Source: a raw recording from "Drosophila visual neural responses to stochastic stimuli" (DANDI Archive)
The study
The authors image neurons of the motion-detection circuit in the optic lobe of living Drosophila by two-photon microscopy while the flies view visual stimuli. They alter ion channel expression in single cell types to ask how the timing of excitatory and inhibitory inputs to the direction-selective T4 and T5 cells relates to the speed tuning of motion detection.

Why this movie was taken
It is one of many recordings collected to measure visual responses in control and manipulated flies; nobody chose it for what it shows, so it may be uneventful. This female fly overexpresses the potassium channel slowpoke in Mi1 neurons, excitatory medulla inputs to T4. Mi1 carries GCaMP6f (brighter when calcium rises; 930 nm excitation). One grey panel shows fluorescence. The clip is an excerpt of 195 frames, 0 to 59.69 s, each an average of 4 raw frames (about 0.31 s apart, using the stated 13 Hz; the series header says 3 Hz, taken to be an error), so faster changes are blurred. Visual stimuli were used, but those shown during this clip are not stored. Stripes or uniform flicker are probably stray stimulus light. Frames appear already motion-corrected (possible black margins and jumps), lightly smoothed, with fixed contrast and no bleaching correction. Scale is not recorded; orientation may be rotated or mirrored.

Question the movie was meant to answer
Does GCaMP6f fluorescence in Mi1 neurons change during the recording, and if so where, when and with what time course?

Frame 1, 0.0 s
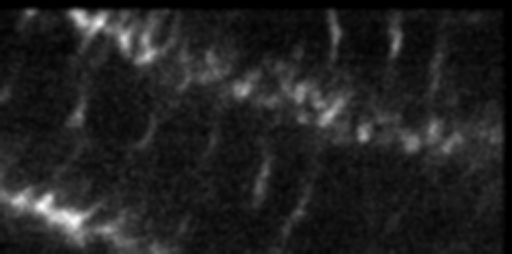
Mi1 neurons repeat once per column of the medulla, so each carries the signal from one point in visual space. From other work, photoreceptors drive lamina cells, chiefly L1, whose glutamate inhibits Mi1. Light increments relieve this inhibition, so Mi1 depolarises, calcium enters, and its terminals release acetylcholine onto T4 dendrites in layer M10. T4 compares this excitation with differently timed inputs from neighbouring columns to compute motion direction. Slowpoke is a calcium-activated potassium channel; extra copies would probably hasten repolarisation and shorten or shrink Mi1 responses, shifting T4's timing. GCaMP6f reports the calcium side of that, with its own kinetics and the 0.31 s sampling blurring fast events.

Here the Mi1 arbors form two layers, a patchy band crossing the medulla and a brighter one at the lower left, joined by thin axons running along the columns. Axons continue on both sides of the middle band, so it is probably the M5 arbors; the other could be M1 or M9/10, since orientation is unknown. The arbors outshine the axons, but one frame cannot separate raised calcium from denser membrane or more indicator. This is a starting level, not evidence of a response.

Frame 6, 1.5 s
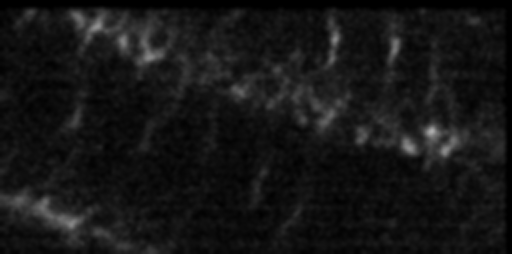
Mi1 arbors in the lower-left layer lose about half their signal between 1.2 and 1.5 s, just as faint horizontal stripes, probably stray stimulus light, begin to appear in the background. The axons below the middle band dim with them. The visual display has therefore probably changed, and calcium in these cells falls, as would happen if L1 resumed inhibiting them. The stripes do not tell us whether the screen became brighter or darker overall.

The fall is not uniform. The far-right arbors of the middle band lose little, so those columns probably see a different part of the stimulus or respond differently to it.

Before that, most arbors and axons dim together at 0.6 s and partly recover at 0.9 to 1.2 s. One axon becomes traceable up to the middle band after the first frame, so movement or refocusing is a serious alternative for those brief swings. With a single coincidence between stripes and signal, a visual response is unproven, and nothing here isolates slowpoke's effect.

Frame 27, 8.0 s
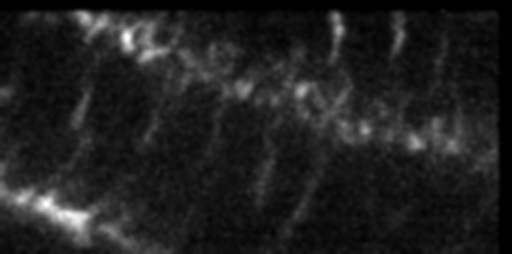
Neighbouring Mi1 columns change in opposite directions while the stripes of stimulus light are present, the best evidence so far of local visual signalling. The leftmost of three axons entering from above gains calcium first and is near its peak by 3.4 s; central arbors of the middle band follow from 2.5 s, are brightest at about 3.4 to 4.9 s, then fade by 6.8 s, while the axon stays bright until about 6.8 s. The far-right arbors hold their signal to 2.5 s and then dim, like a transient. In other work a full-field light step gives Mi1 a calcium peak that relaxes to a plateau within 2 s (PMC6845231).

Meanwhile the lower-left layer and left arbors stay dim, faintest at 5.8 s. The stripes vanish at about 6 s, and the layer starts to recover at 6.2 s and is bright by 8.0 s. A stimulus that excites central columns while L1, perhaps with surround inhibition, suppresses others would do this. The bright arbors keep their form, so focus drift alone is unlikely, although the axons below them stay dim and the 8.0 s rise comes with a small image shift.

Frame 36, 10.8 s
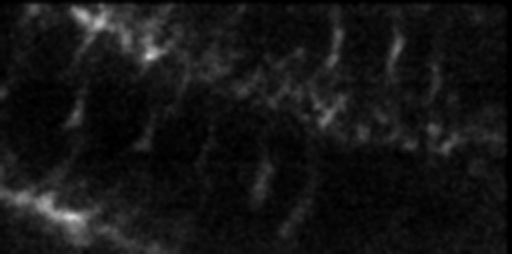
Mi1 arbors of the lower-left layer hold a high signal from 8.0 to 10.5 s, and the axons below the middle band stay bright with them. No stimulus stripes are visible in the background throughout, so this is the opposite state to the one at 2 to 6 s: calcium is probably high in these cells because the display no longer drives L1 to inhibit them.

A shorter change rides on this. Middle-band arbors dim by 8.6 to 8.9 s, rise to a shared peak at 9.5 s across left, central and right columns, and mostly stay raised to 10.5 s. Arbor outlines alternate between ring-like and Y-shaped forms from one sample to the next, so movement probably contributes. Yet arbors are brighter later in matched views, and the middle of the three entering axons stays brightest at 9.5 to 10.2 s, which refocusing alone explains poorly.

The 10.8 s fall is less secure. Both layers, the entering axons and the out-of-focus background drop together within one sample, as an optical or movement effect would cause.

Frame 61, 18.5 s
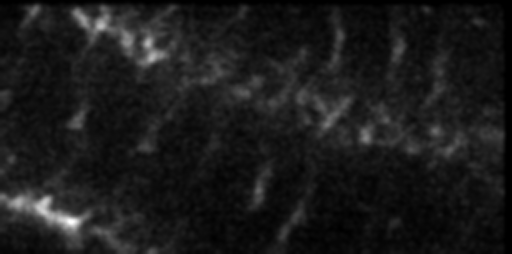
Mi1 cells repeat their earlier pattern as the stripes of stimulus light return from 11.4 to about 16.3 s, ten seconds after they first appeared. The lower-left layer and the axons below the band lose most of their signal by 12.0 s, stay low until the stripes vanish, then recover by 16.9 to 17.2 s. A fall and a recovery locked twice to the display are more likely calcium than chance tilting of the tissue. Several axons and arbors elsewhere keep their place and sharpness. The image does shift slightly at 17.2 s, so refocusing may exaggerate the recovery.

The middle band behaves differently. The far-right arbors brighten briefly at 11.4 to 11.7 s, as the stripes return. The Y-shaped arbor and its neighbours stay dim at first, then gain calcium between 14.2 and 16.0 s with the axons entering from above, stay bright to 17.2 s and fade by 18.5 s. They rose much earlier during the first striped period, so these columns follow local features of the stimulus that differ between repeats, not simply the display's alternation.

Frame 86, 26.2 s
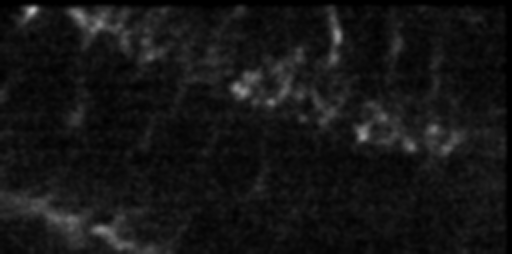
Mi1 activity moves between groups of columns as the display changes again. The lower-left layer, left arbors and their axons are bright to 21.2 s; when the stripes of stimulus light return at 21.2 s they fade and are low by 22.5 s. This third loss comes about ten seconds after the second, so it probably reflects renewed inhibition of these cells rather than chance refocusing.

The far-right arbors do the reverse. They brighten from 21.5 s, peak at 22.2 s with the same pattern of spots, and are nearly back to their starting level by 22.8 s, as a brief response to the stimulus change would be. The leftmost of the three entering axons rises more slowly and stays near its peak from 22.8 to 23.7 s, while the arbors beneath it brighten little. Calcium can therefore rise in one Mi1 process without an equal rise in the nearest arbor, unless they belong to different cells. The spot beside the right-hand ring brightens again at 24.3 s.

Nearly everything is dim at 25.5 s, and the central and right arbors partly recover by 26.2 s, around the time the stripes fade. This order is not a simple sweep across columns.

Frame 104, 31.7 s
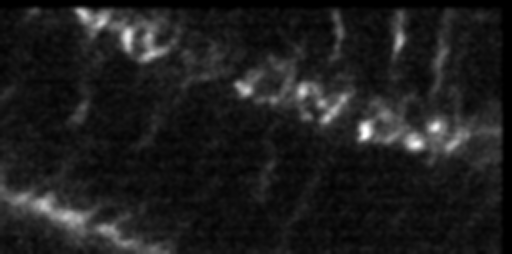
Mi1 neurons in many columns probably take up calcium together between 31.4 and 31.7 s, just as the stripes of stimulus light return after about five seconds without them. Central and right middle-band arbors have been low since 27.1 s; they now brighten sharply with the left arbors and the two rightmost entering axons. The far-right arbors also brightened as stripes returned at 11.4 and 21.5 s, so a response to the display change is likely. Release from L1's inhibition would do this, and terminals would then probably release more acetylcholine onto T4.

The rise is not uniform: the leftmost entering axon stays dimmer than at 26.2 s. Focus changes too, because the central axon below the band is clear during the quiet spell but faint at 31.7 s. Yet the left, Y-shaped and right arbors are brighter at 31.7 s than in a similar view at 26.2 s, so refocusing alone is unlikely.

The lower-left layer had recovered by 28.3 s, after the stripes left, and has not yet fallen at 31.7 s. The two layers therefore do not simply trade brightness as tilting would predict.

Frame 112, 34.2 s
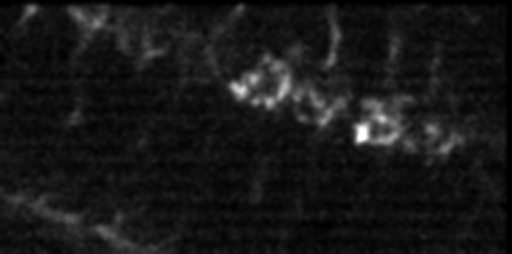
The shared calcium rise in Mi1 peaks near 32.0 s and then ends in some columns but not others, while the stripes of stimulus light persist. The Y-shaped and far-right arbors fade over about a second, mostly by 32.9 to 33.2 s, while keeping recognisable outlines. In other work Mi1's calcium response to a light step also relaxes within about 2 s (PMC6845231), so a transient response could explain this without a second stimulus change. Two ring-shaped arbors among them stay bright, as if their columns still receive excitation. One spot beside the right-hand ring is saturated in most of these frames, so its course can only partly be read.

The axons entering from above also diverge: the two right ones decline, while the left one dips at 33.2 s and recovers by 34.2 s. The lower-left layer falls by more than half by 34.2 s, the fourth such loss after stripes return, so renewed inhibition of those cells probably adds to any refocusing. The left arbors dim too and lose some of their shape.

Extra slowpoke could hasten repolarisation, but this decay also includes stimulus timing, calcium clearance and GCaMP6f kinetics, so it cannot be attributed to the channel.

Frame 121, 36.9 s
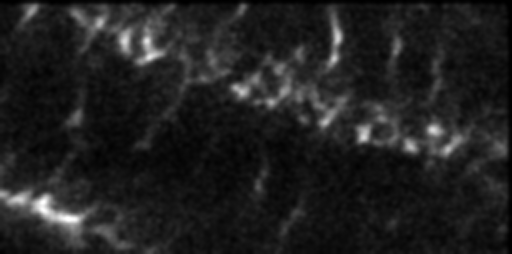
Mi1 cells in the right-hand ring column lose their lingering calcium after 34.5 s, falling by about half by 36.3 s with the outline kept; the central ring fades only slightly. The spot beside the right-hand ring remains partly saturated until 35.4 s and then also dims. Excitation that outlasted their neighbours' has probably ended in the right-hand column but not fully in the central one. The leftmost entering axon meanwhile gains calcium, roughly doubling between 34.2 and 36.3 s, so these columns are not following one common signal.

A second change follows once the stripes of stimulus light vanish at about 36.0 s. The lower-left layer, at its lowest at 35.7 s, starts to recover at once and is bright by 36.6 to 36.9 s, together with the axons below the band and the left and far-right arbors. The same recovery followed the end of stripes at about 6, 16 and 26 s, so release from inhibition when the display changes is the likeliest cause. The layer's adjoining right-hand segment dims slightly as it looks more branched, so a focal shift may exaggerate the jump, and its speed should not be taken as the speed of calcium entry.

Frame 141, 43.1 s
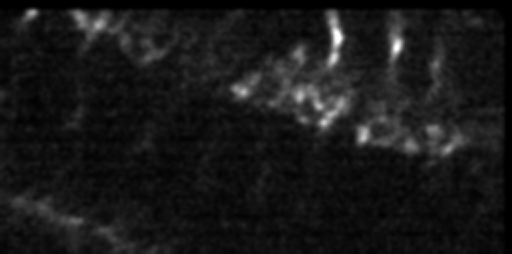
Mi1 cells in the right and central columns probably take up calcium as the stripes of stimulus light return at about 41.2 s, though not in step. The far-right arbors brighten from 41.5 s and peak near 42.5 s, as they did soon after earlier returns; the entering axons brighten by 42.2 s and keep rising; the central arbors follow by 43.1 s, as the far-right ones weaken. Their outlines persist. One display change followed by different local stimulation in each column could explain this order.

Before that, without stripes, the middle band is not simply quiet. It dims at 37.2 s, recovers at 38.2 to 38.5 s together with the left arbors and the lower-left layer, then drifts lower by 40.0 s. The left arbors and lower-left layer stay high to 40.9 s.

The lower-left layer then loses most of its signal between 41.2 and 42.2 s, with the axons below the band, the fifth such loss after stripes return. Falling calcium under renewed inhibition is now more likely than refocusing alone, although the image shifts by 43.1 s. Opposite changes in different columns could reflect surround inhibition, but that remains a guess.

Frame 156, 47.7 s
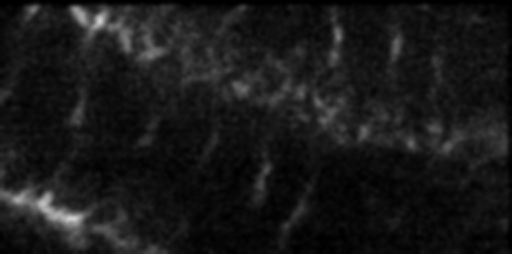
Mi1 calcium probably rises in successive columns here, moving from the right of the middle band toward the left, while the stripes of stimulus light are present. The far-right arbors fade after 43.1 s, as a ring of central arbors strengthens by 44.3 s. The two left entering axons peak at the same time, at 44.3 s. The next ring to the left, with an axon leaving it, follows by 45.5 s and peaks at 46.2 s, when the central ring and left arbors are also bright. A bright feature crossing neighbouring points of visual space could lift L1's inhibition in this order, the kind of sequence T4 compares across columns. It is a single passage, and the ring outlines sharpen as they brighten, so refocusing could produce part of it.

After 46.2 s both rings and the entering axons fade within about 1.5 s, as the stripes vanish at about 46.5 s. The lower-left layer and the axons below the band recover from 47.1 s. This is again the order seen when earlier striped periods ended, so a stimulus-locked calcium rise is the likelier reading, with some return of focus possible.

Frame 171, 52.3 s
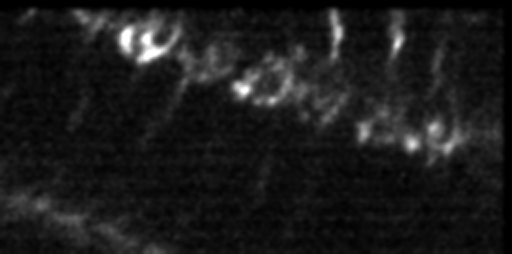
Mi1 cells in several middle-band columns take up calcium from 51.4 s as the stripes of stimulus light return. The ring-shaped left arbor keeps its outline but reaches saturation by 51.7 s, hiding its true peak, and the far-right arbors and entering axons brighten with it. The left ring did not respond this way when stripes returned ten seconds earlier, so the display change alone does not determine its response; local stimulus content probably differs between repeats. The central ring strengthens last, by 52.3 s, as the neighbouring Y-shaped arbor fades and the image shifts, so its timing is less secure.

The lower-left layer and lower axons dim over the same second, the sixth such loss, so inhibition of those cells probably contributes along with any loss of focus. If the layer is M9/10, output to T4 would fall in those columns, but its identity is unknown.

Before the stripes return, all structures rise together at 49.5 s from a low at 49.2 s, fall back by 50.5 s, and rise again at 50.8 s. Both layers, the lower axons and partly the background share these swings, so they may be optical or movement effects rather than calcium.

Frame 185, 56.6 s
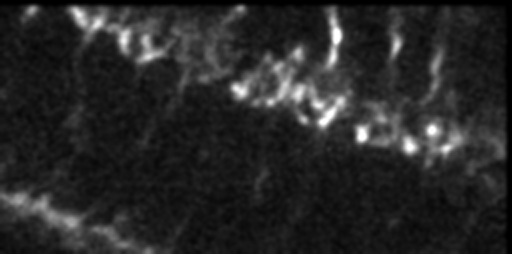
Mi1 calcium falls and rises again in many columns while the stripes of stimulus light are still present. The left ring drops out of saturation by 52.9 s and fades to its low at about 54.8 s, and the far-right arbors dim sooner, by 53.2 s. Both regain similar outlines by 56.0 to 56.6 s as the Y-shaped arbor brightens strongly. A broad increment within the stimulus, lifting L1's inhibition in all these columns, could explain this shared rise. A slight lift in background at 56.6 s adds little to it.

Columns between them differ. The central ring stays bright throughout, and the ring to its left peaks with its axon near 53.5 to 53.8 s, then fades by 55.1 s. The outermost left arbors climb steadily from 53 s and peak at 56.0 s, while the left ring beside them is still near its low at 55.7 s. Such differences between neighbours point to local stimulation, although image shifts mean focus may contribute. The leftmost entering axon stays bright while the Y-shaped arbor beneath it dims, so axon and arbor signals are not interchangeable.

The stripes fade by 56.6 s, and the lower-left layer begins to brighten and sharpen, as it did after every earlier striped period.

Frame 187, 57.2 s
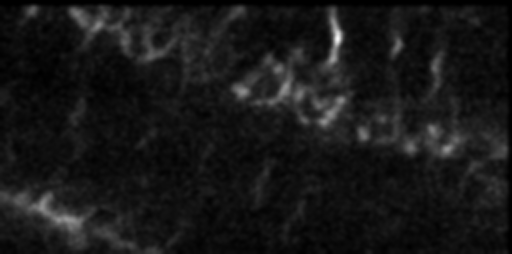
Mi1 cells along the whole middle band lose calcium together just after the stripes of stimulus light have gone, ending the rise that peaked around 56.6 s. The left ring, Y-shaped arbor, central ring and far-right arbors dim modestly by 56.9 s, then steeply by 57.2 s, with most outlines recognisable. The background lift has also gone by 56.9 s. A change of display that returned L1's inhibition to these columns would fit, and it is opposite to what the lower-left layer does when stripes end. Central columns also lost signal when earlier striped periods ended, most clearly at 46 to 47 s.

The leftmost entering axon falls least, by about a third, while the arbor beneath it and the two axons to its right lose about half, so calcium may clear more slowly there or that axon remains better focused.

Focus also changes: the lower-left layer looks sharper at 57.2 s without becoming brighter. The steepness of the fall is therefore no clean measure of calcium clearance, nor of slowpoke's effect.

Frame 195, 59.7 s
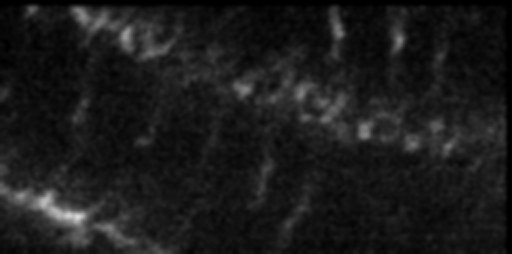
Mi1 cells across the medulla probably take up calcium again by 58.8 s, but brain movement obscures when the rise starts. Both layers and the axons between them nearly vanish and blur at 58.2 s, so this low is mainly tissue leaving focus or smearing within the averaged frame, not L1's inhibition returning. By 58.8 s the Y-shaped arbor and the spot beside the right-hand ring outshine their 57.2 s level, and the lower-left layer is brighter too. All dim by 59.4 s with outlines largely kept, then partly recover at 59.7 s. Brief stimulus events could do this, but nearly every structure changes in parallel, so a shared optical or motion effect remains possible.

The slower trend is firmer. With no stripes of stimulus light visible, the lower-left layer is again bright and the axons below the band are clear, as in every earlier interval without stripes, while the leftmost entering axon finally weakens and stays below its 57.2 s level. The middle entering axon is brighter than at 57.2 s in most later frames. This divergence favours cell-specific calcium change that one focal shift would not give. Without a record of what was shown, slowpoke's effect remains unresolved.

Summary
Mi1 neurons, one per medulla column, relay light increments to T4. From other work, L1 inhibits Mi1, so brightening releases Mi1, calcium enters and acetylcholine release follows. Here the clearest signal follows the display. Faint stripes, probably stray stimulus light, appear for about 5 s in every 10 s, from about 1.3, 11.4, 21.2, 31.4, 41.2 and 51.2 s. Each time, Mi1 arbors in the lower-left layer (M1 or M9/10) and the axons below the middle band (probably M5) lose fluorescence, and they recover when the stripes end. Other columns differ: the far-right arbors brighten briefly soon after most stripe onsets, and the central ring and leftmost entering axon are usually brighter during stripes. Further local changes ride on this, such as the broad rise at 31.4 to 32.0 s and a leftward progression to 46.2 s. Movement adds shared flicker, notably at 58.2 s. Extra slowpoke probably hastens repolarisation, but its effect cannot be isolated here.

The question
Yes. Mi1 GCaMP6f fluorescence changes repeatedly, and much of this is probably stimulus-locked calcium. The lower-left layer falls by about 60 to 80% after each of six stripe onsets, is half down within roughly a second, and recovers over about 0.5 to 3 s after the stripes end. Far-right arbors peak about 0.5 to 1.3 s after most onsets and fade within about 2 s. Axons and arbor spots keep their position and width in both phases, and a control fly and four other manipulated flies also show mostly lower Mi1 signal during stripes, so refocusing alone is unlikely. Whether the striped phase is brighter or darker, and what pattern it carries, is not recorded, so ON and OFF responses cannot be assigned. Changes lasting one or two samples are often shared by all structures and are weak evidence of calcium.

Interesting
1. Columns and layers respond in opposite directions to the same display change: the lower-left layer falls while the leftmost entering axon usually rises (for example 2 to 6, 22 to 25 and 42 to 46 s). Receptive fields on different parts of the screen, or surround inhibition, could explain it. Confidence is high that they differ, low about why. Local flashes at known positions, with all layers of single Mi1 cells imaged, would test it.

2. Ring arbors kept their signal for seconds after neighbours faded (32.9 to 34.5 s). Their columns may have received longer excitation, or their cells may clear calcium more slowly, for example through unequal slowpoke expression. Confidence is moderate that they differ and low about why. Repeating identical flashes with a calcium-independent red marker and slowpoke staining would separate these causes.

3. The leftmost entering axon stayed bright while the arbor beneath it was dim (22.8 to 23.7 and about 53 to 55 s). Calcium may be handled separately along one Mi1 cell, so an axon may not report its arbor's output. Confidence is low, because cell identity is uncertain. Single-cell labelling, with calcium and voltage imaged in both compartments, would test it.

